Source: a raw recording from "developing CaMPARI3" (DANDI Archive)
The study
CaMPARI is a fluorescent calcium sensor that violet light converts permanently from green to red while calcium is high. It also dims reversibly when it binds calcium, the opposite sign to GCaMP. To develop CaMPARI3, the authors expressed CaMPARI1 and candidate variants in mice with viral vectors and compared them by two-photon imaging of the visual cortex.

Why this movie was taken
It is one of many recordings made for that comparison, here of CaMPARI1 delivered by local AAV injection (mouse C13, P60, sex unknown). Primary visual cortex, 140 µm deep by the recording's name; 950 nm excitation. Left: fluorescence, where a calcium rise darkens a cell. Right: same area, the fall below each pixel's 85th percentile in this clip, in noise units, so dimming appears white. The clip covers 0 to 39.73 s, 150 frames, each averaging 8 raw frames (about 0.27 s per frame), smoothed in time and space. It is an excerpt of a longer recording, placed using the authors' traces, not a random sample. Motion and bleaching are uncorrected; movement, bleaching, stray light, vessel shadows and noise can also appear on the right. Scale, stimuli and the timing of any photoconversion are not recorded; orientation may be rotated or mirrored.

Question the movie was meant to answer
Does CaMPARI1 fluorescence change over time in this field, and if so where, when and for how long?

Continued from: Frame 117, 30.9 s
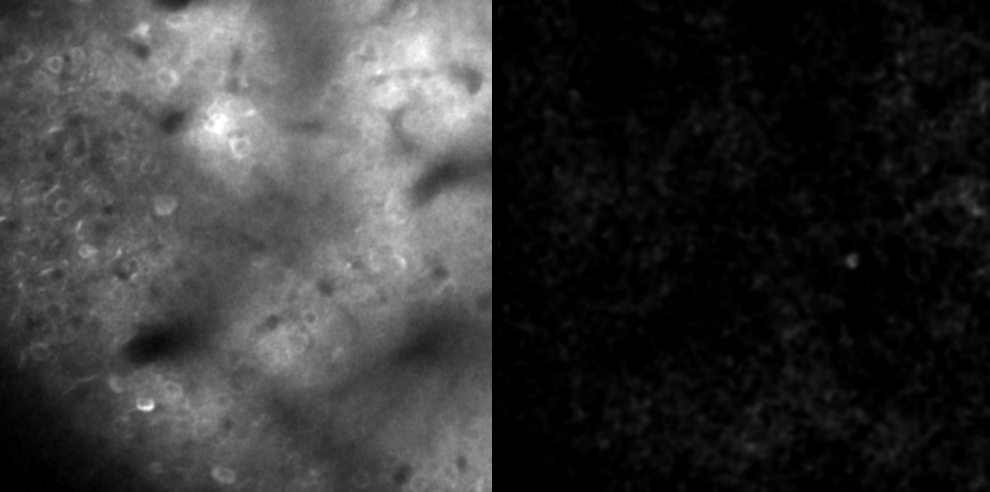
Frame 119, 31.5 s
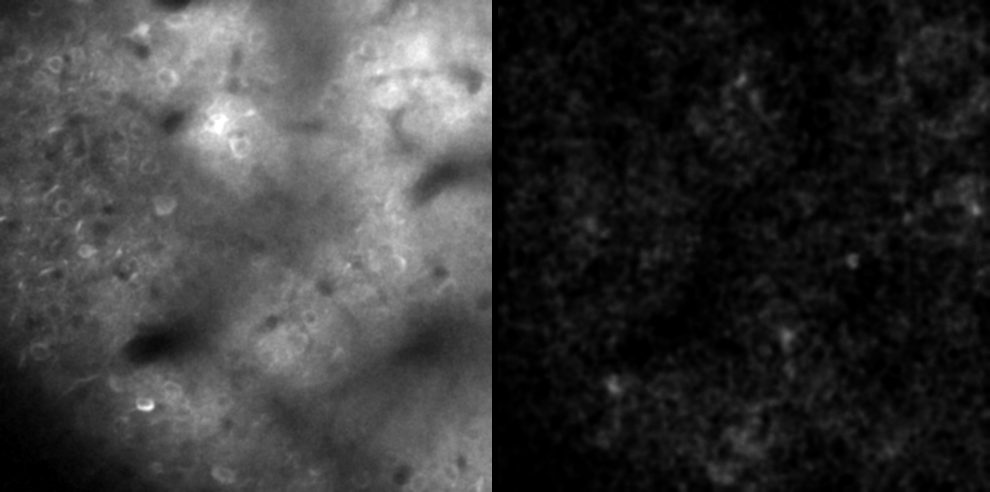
A fourth round of activity is under way, and cell bodies and neuropil load together. Dimming already present at 30.9 s deepens through 31.5 s across nearly the whole field, as expected if many axons and dendrites take up calcium from shared input, although a small focus shift or falling light could add to it.

Several somata fall much further than this haze. The lower-left soma drops from 5% to 17% below its reference between 30.9 and 31.5 s, the lower-edge soma from 4% to 10% and the lower central site from 6% to 12%, whereas the field loses about 2 to 3%. In the dimming map the first and last stand out at once and the lower-edge cell only just, because the surrounding haze partly hides it. Patches in the upper central tissue and at the right margin barely exceed the haze. The somata do not wait for the neuropil, so there is no need to suppose that neuropil input builds up first. The steepest field-wide fall, near 31 s, again comes about 12 s after the previous one, supporting recurrent input to a partly shared subset.

The small site right of centre deepens by only 1%, so it joins the shared change at most.

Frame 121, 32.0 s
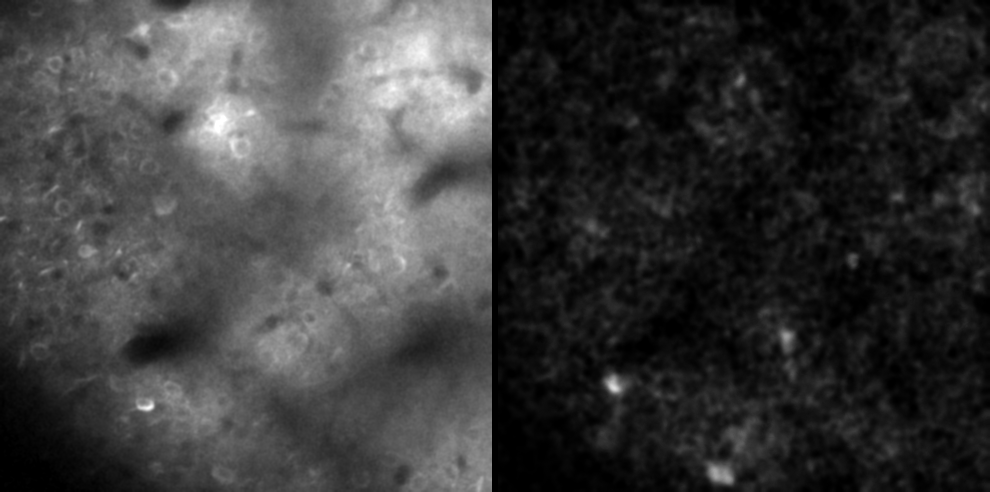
The two neurons most consistently active in earlier rounds are loading calcium fast. From 31.5 to 32.0 s the lower-left soma falls from about 17% to 27% below its reference and the lower-edge soma from about 10% to 19%, where it becomes a compact, soma-sized patch; the lower-edge cell runs about 0.3 s behind. The lower central site grows more modestly.

The neuropil dimming increases by only about 1% meanwhile, so falling light or a general focus shift would not easily explain these local rises. Input shared with the neuropil may be driving a subset past spike threshold, although slow sensor binding and temporal smoothing blur the order. The crescent-shaped upper-left soma is dimming too, now about 12% down, but the haze around it keeps it from standing out; the ringed soma above it has lost about 7%. Both started with the others and are building more slowly.

The small site right of centre holds its dip unchanged as these somata strengthen, which separates it from this round and leaves slow drift and sustained local calcium both open.

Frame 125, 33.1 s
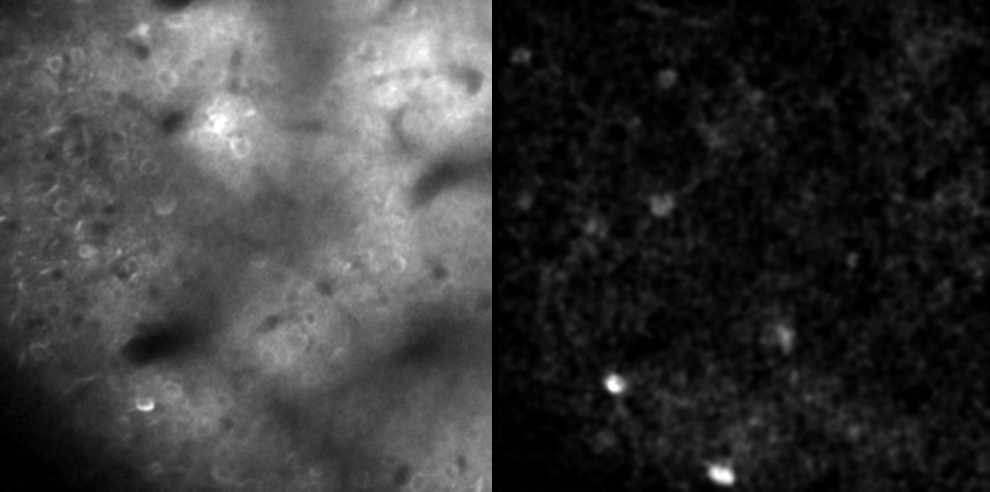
The fourth round continues in the same subset of neurons, each building at its own pace. The lower-left and lower-edge somata keep dimming to 33.1 s, so calcium entry still seems to exceed removal nearly two seconds after the round's steepest start, though slow sensor binding could prolong the rise. From about 32.5 s the crescent-shaped upper-left soma emerges clearly from the fading haze, its cytoplasm slightly darker in the fluorescence itself, together with the ringed soma above it. A fainter ring-shaped dip near the upper left corner, also building since about 31.5 s, reaches its deepest near 33.1 s and may be another member. The crescent cell began with the others but takes longer to deepen, as in the second and third rounds. That fits weaker or longer-lasting drive better than input that arrives late.

Meanwhile the neuropil dimming fades, mainly in the upper right tissue and at the right margin. Opposite trends again favour cell-specific calcium over falling light or a general focus shift. The lower central site does not grow further, so its response is probably weaker or mostly neuropil.

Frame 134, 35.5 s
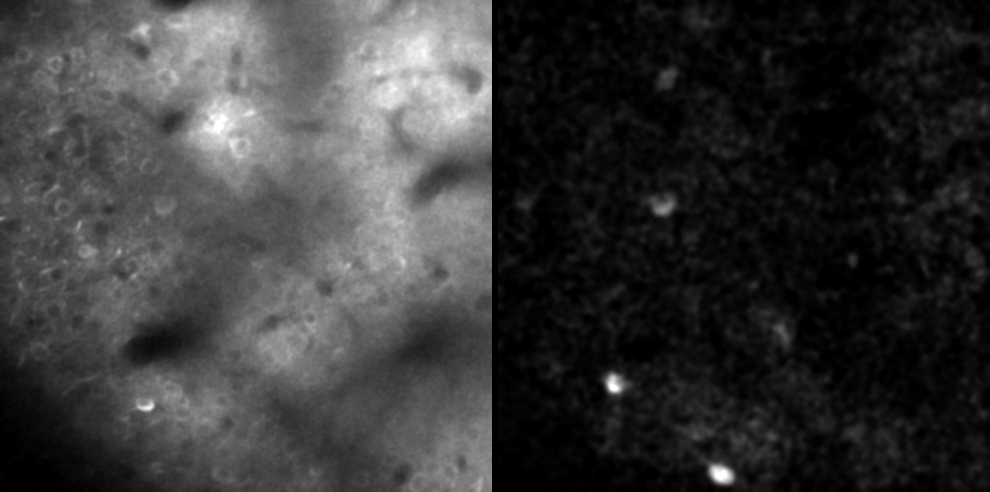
The most active neurons probably hold high calcium on a plateau while weaker participants clear theirs. The lower-left and lower-edge somata stay strongly dimmed from 33.1 to 35.5 s, about four seconds after the lower-left dip became clear, at roughly a third below rest. Continued firing could balance removal, but slow clearance or sensor release would look similar, and the display is nearly saturated there, hiding small changes. The lower-left dip shrinks slightly by 35.5 s, perhaps the first sign of recovery.

The crescent-shaped soma deepens by about a third until about 34.9 s, again peaking later than its partners as in the third round, and then starts to ease. The ringed soma above it persists weakly, while the faint ring near the upper left corner weakens from about 34.4 s and is nearly lost in the background by 35.5 s, suggesting brief or weak firing.

The lower central site fades from about 33.9 s into an elongated, diffuse patch, so it may include a dendrite or neuropil. With the somata holding as this site and part of the background recover, shared brightening cannot be the whole explanation.

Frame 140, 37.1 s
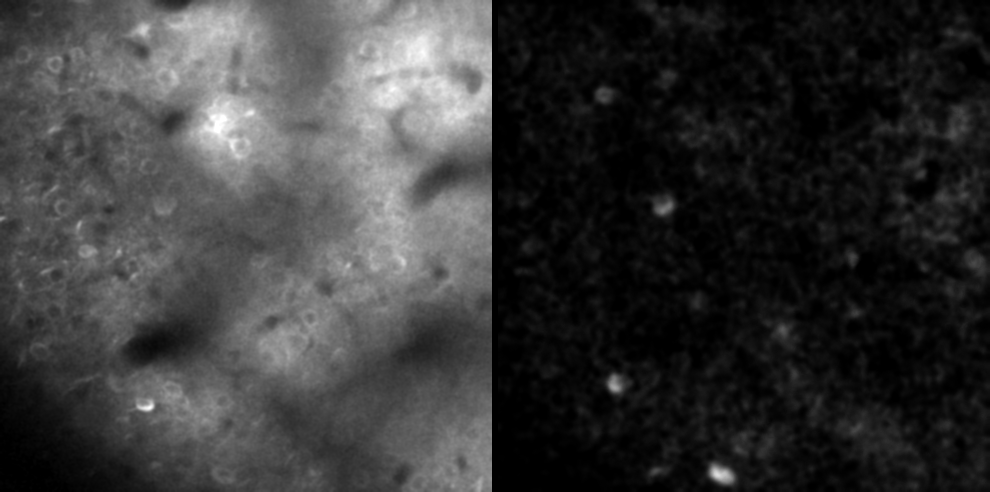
The fourth-round neurons are probably separating in their calcium handling. The lower-left soma, whose shrinking dip hinted at recovery at 35.5 s, weakens steadily through 37.1 s, so removal now seems to exceed entry. The lower-edge soma stays strongly dimmed but has lost about a fifth of its dip. The crescent-shaped cell eases before 36 s and then holds, while the ringed soma above it fades. Unequal firing, buffering or clearance could each produce this divergence.

Neuropil dimming eases in the lower tissue but builds from about 36.5 s in the upper right and toward the right margin. Brightening of the whole field therefore does not explain the lower-left recovery, though a slight tilt could shift the background this way.

From about 36.4 s another upper-left soma dims as a ring, already about 14% below rest by 37.1 s. It is the soma that dimmed as the second and third rounds faded, near 13.9 and 25.9 s, so this is probably a third strong calcium rise at the same point of a roughly 12 s cycle. A faint new spot beside the lower-edge neuron needs confirmation.

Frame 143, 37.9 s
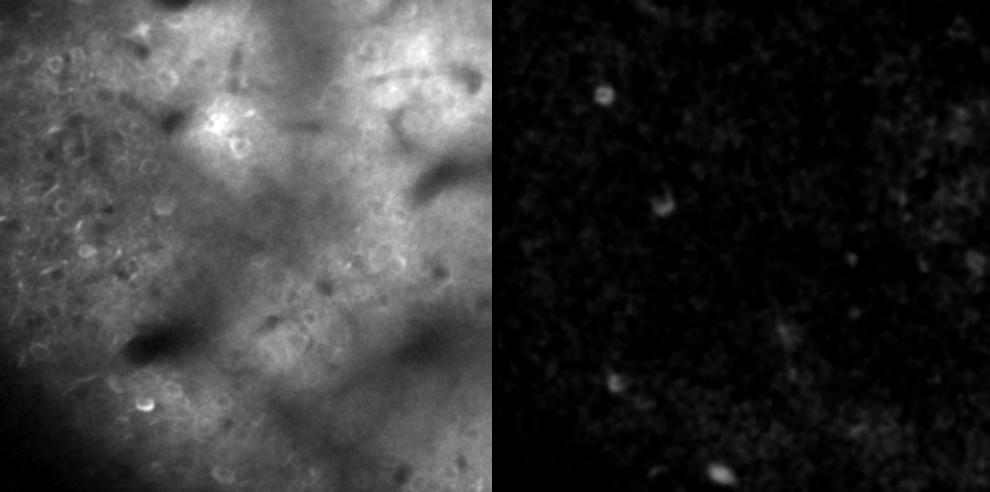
The upper-left ringed soma is probably undergoing a genuine calcium rise: its dip, new at 37.1 s, strengthens until about 37.6 s and then holds. The ring sharpens around an unchanged centre, as expected of calcium binding the sensor in cytoplasm around a sensor-poor nucleus; a cell sliding sideways would more likely dim on one side. The rise runs against recovery almost everywhere else, so falling light or a general focus shift does not explain it.

The fourth-round neurons are meanwhile clearing calcium. The lower-left soma fades furthest, the lower-edge one now declines clearly from its plateau, and the crescent-shaped cell thins to a U-shaped rim. Neuropil dimming also falls, so shared brightening probably adds to these recoveries. It lingers toward the right margin, where a soma-sized site persists, so regional input or slight tilt remains possible. The faint spot beside the lower-edge neuron fades, giving no support for a new response there.

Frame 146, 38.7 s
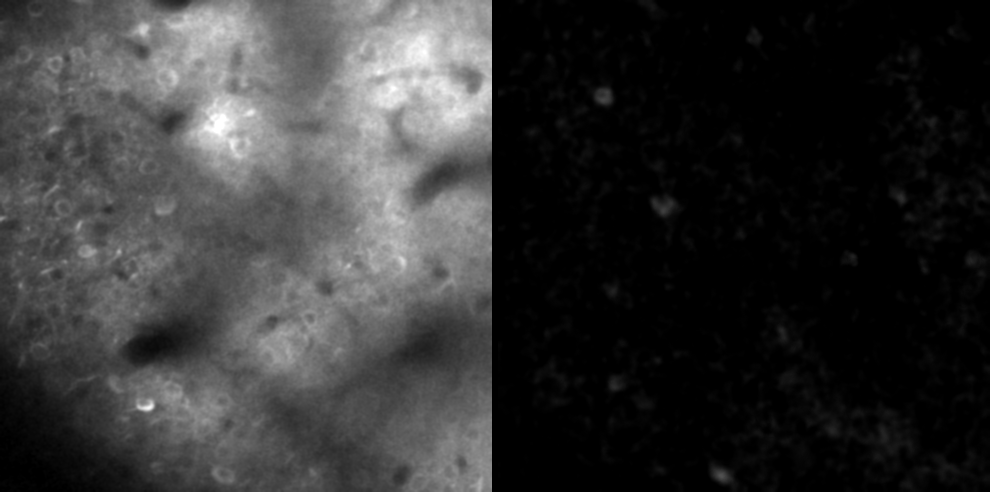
The fourth round is probably ending, with all participating neurons in net calcium clearance. The lower-edge and lower-left somata recover side by side; by 38.7 s each keeps about a third of its largest dip, though the dimming map, which compresses weak signals, already shows them as remnants. The lower-left cell began slightly earlier and stays slightly ahead.

The upper-left ringed soma has passed its peak and fades from about 38.1 s, with about two thirds of its dip left at 38.7 s. Its episode has lasted just over two seconds so far, with a single sharp peak and no plateau, as a brief burst of spikes would produce.

The crescent-shaped cell barely weakens until 38.4 s, then begins to fall; its dip fills out slightly. It started from a shallower dip and ends at about the same depth as the other two, so in relative terms it again lags. Calcium probably stays high there through continued firing or slow removal, though the change of shape could be a small shift.

Neuropil dimming also drops across the field, so a shared brightening likely steepens these recoveries. Only faint patches remain in the lower tissue and toward the right margin.

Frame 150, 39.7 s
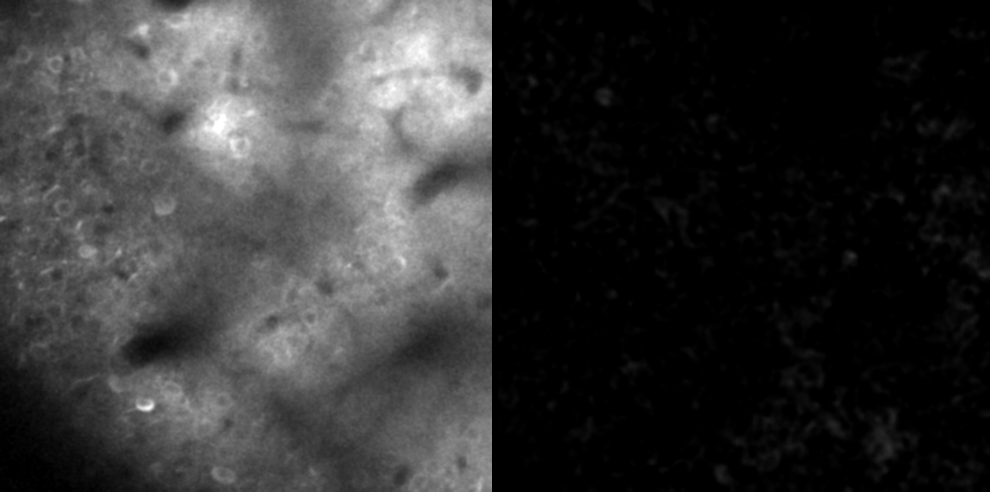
The fourth round ends with calcium largely but not fully cleared from its neurons. At 39.7 s the lower-left soma is about 4% below its reference and the lower-edge and crescent-shaped somata about 7%, so each has regained most of its fluorescence although the dimming map looks almost empty. The crescent cell's remnant is triangular, with a thin curved strand below. This could be calcium lingering in a dendrite, but a slight shift of fine processes is as likely.

The upper-left ringed soma recovers slowly and still shows a weak ring: its rise of about one second is followed by a decay that needs about two seconds to reach half, close to what slow calcium release by CaMPARI1 would give.

Faint neuropil dimming regrows at the lower right and right margin, and the small site right of centre persists; slow drift could explain both.

Overall, CaMPARI1 dims reversibly for seconds in a recurring subset of somata, and a second, smaller set dims as that subset recovers, both about every 12 s. Calcium is the probable cause, over a shared background change of uncertain origin.

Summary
Firing lets calcium into a neuron, where it binds CaMPARI1 and dims it; as calcium is cleared and the sensor releases it, fluorescence recovers. In this patch of visual cortex, a few somata dimmed and recovered repeatedly while most labelled neighbours showed no clear change. Some were already dim at 0 s and recovered by about 4.8 s. Three further rounds began near 7, 19 and 31 s, about 12 s apart; recovery was well advanced by 13 and 25 s, and nearly complete at the end of the clip. The lower-left and lower-edge somata took part each time, losing up to about a third of their displayed fluorescence. The crescent-shaped upper-left soma started with them but deepened more slowly and peaked later in the third and fourth rounds. A second, smaller set dimmed as each round faded: a ringed upper-left soma (2.4, 13.9, 25.9 and 37.6 s) and a bottom-edge cell, strong near 25.6 s and weak in the other cycles. The neuropil dimmed by 3 to 5% along with the somata. It could be calcium in axons and dendrites, or a shared change in focus or light.

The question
Largely answered. CaMPARI1 fluorescence does change, reversibly, in selected somata for about three to eight seconds. The clearest are the lower-left and lower-edge neurons: strongly dimmed at 10.7 and 33.1 s, near background at 25.6 s and mostly recovered at 39.7 s, when both also look brighter in the fluorescence itself. The bottom-edge cell stands out at 25.6 s. The tissue shifts sideways by less than a quarter of a pixel between bright and dim phases, far less than a soma, and ring or crescent shapes and unequal timing also favour calcium over movement; focus change is not excluded. Recovery by half takes one to two seconds, so CaMPARI1's slow calcium release, about 0.3 per second when purified [PMC6202339], probably sets part of it and firing may end well before the dip does. The diffuse background, some field-edge sites and the small site right of centre remain ambiguous. Without spike recordings or stimulus times, calcium is a probable cause, not a proven one.

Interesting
1. The 12 s cycle is probably a timed stimulus. Field-wide falls come at 6.9, 19.2 and 31.2 s. Three other CaMPARI1 recordings, one of them from this animal, show falls at the same phase of a 12 s cycle counted from the start of each recording, within about half a second. An internal rhythm would not keep that phase. Published CaMPARI2 imaging in this cortex used 4 s drifting gratings and 8 s of blank screen [PMC6202339], which matches the period. Confidence is high for a timed event, moderate for a visual one. Test: align the full recording to stimulus logs.

2. A ringed upper-left soma dims as every round fades, at one position and about 12 s apart, beginning about two seconds after the main cells start to recover. It may respond to the blank or to stimulus offset, or be released from inhibition. Confidence is high for the recurrence, low for the mechanism. Test: vary stimulus duration and direction, and image identified interneurons.

3. Somata and neuropil start to dim within a few tenths of a second of each other. In the dimming map the neuropil appears first, largely because cells that rest above their reference must fall further to show. In other work, neuropil responses to gratings in this layer are reliable and coherent over at least 200 µm [PMC5519560], so shared visual input is plausible. Confidence is low, because a change in focus or light could add to it. Test: co-image a calcium-insensitive red marker and record spikes from single cells.

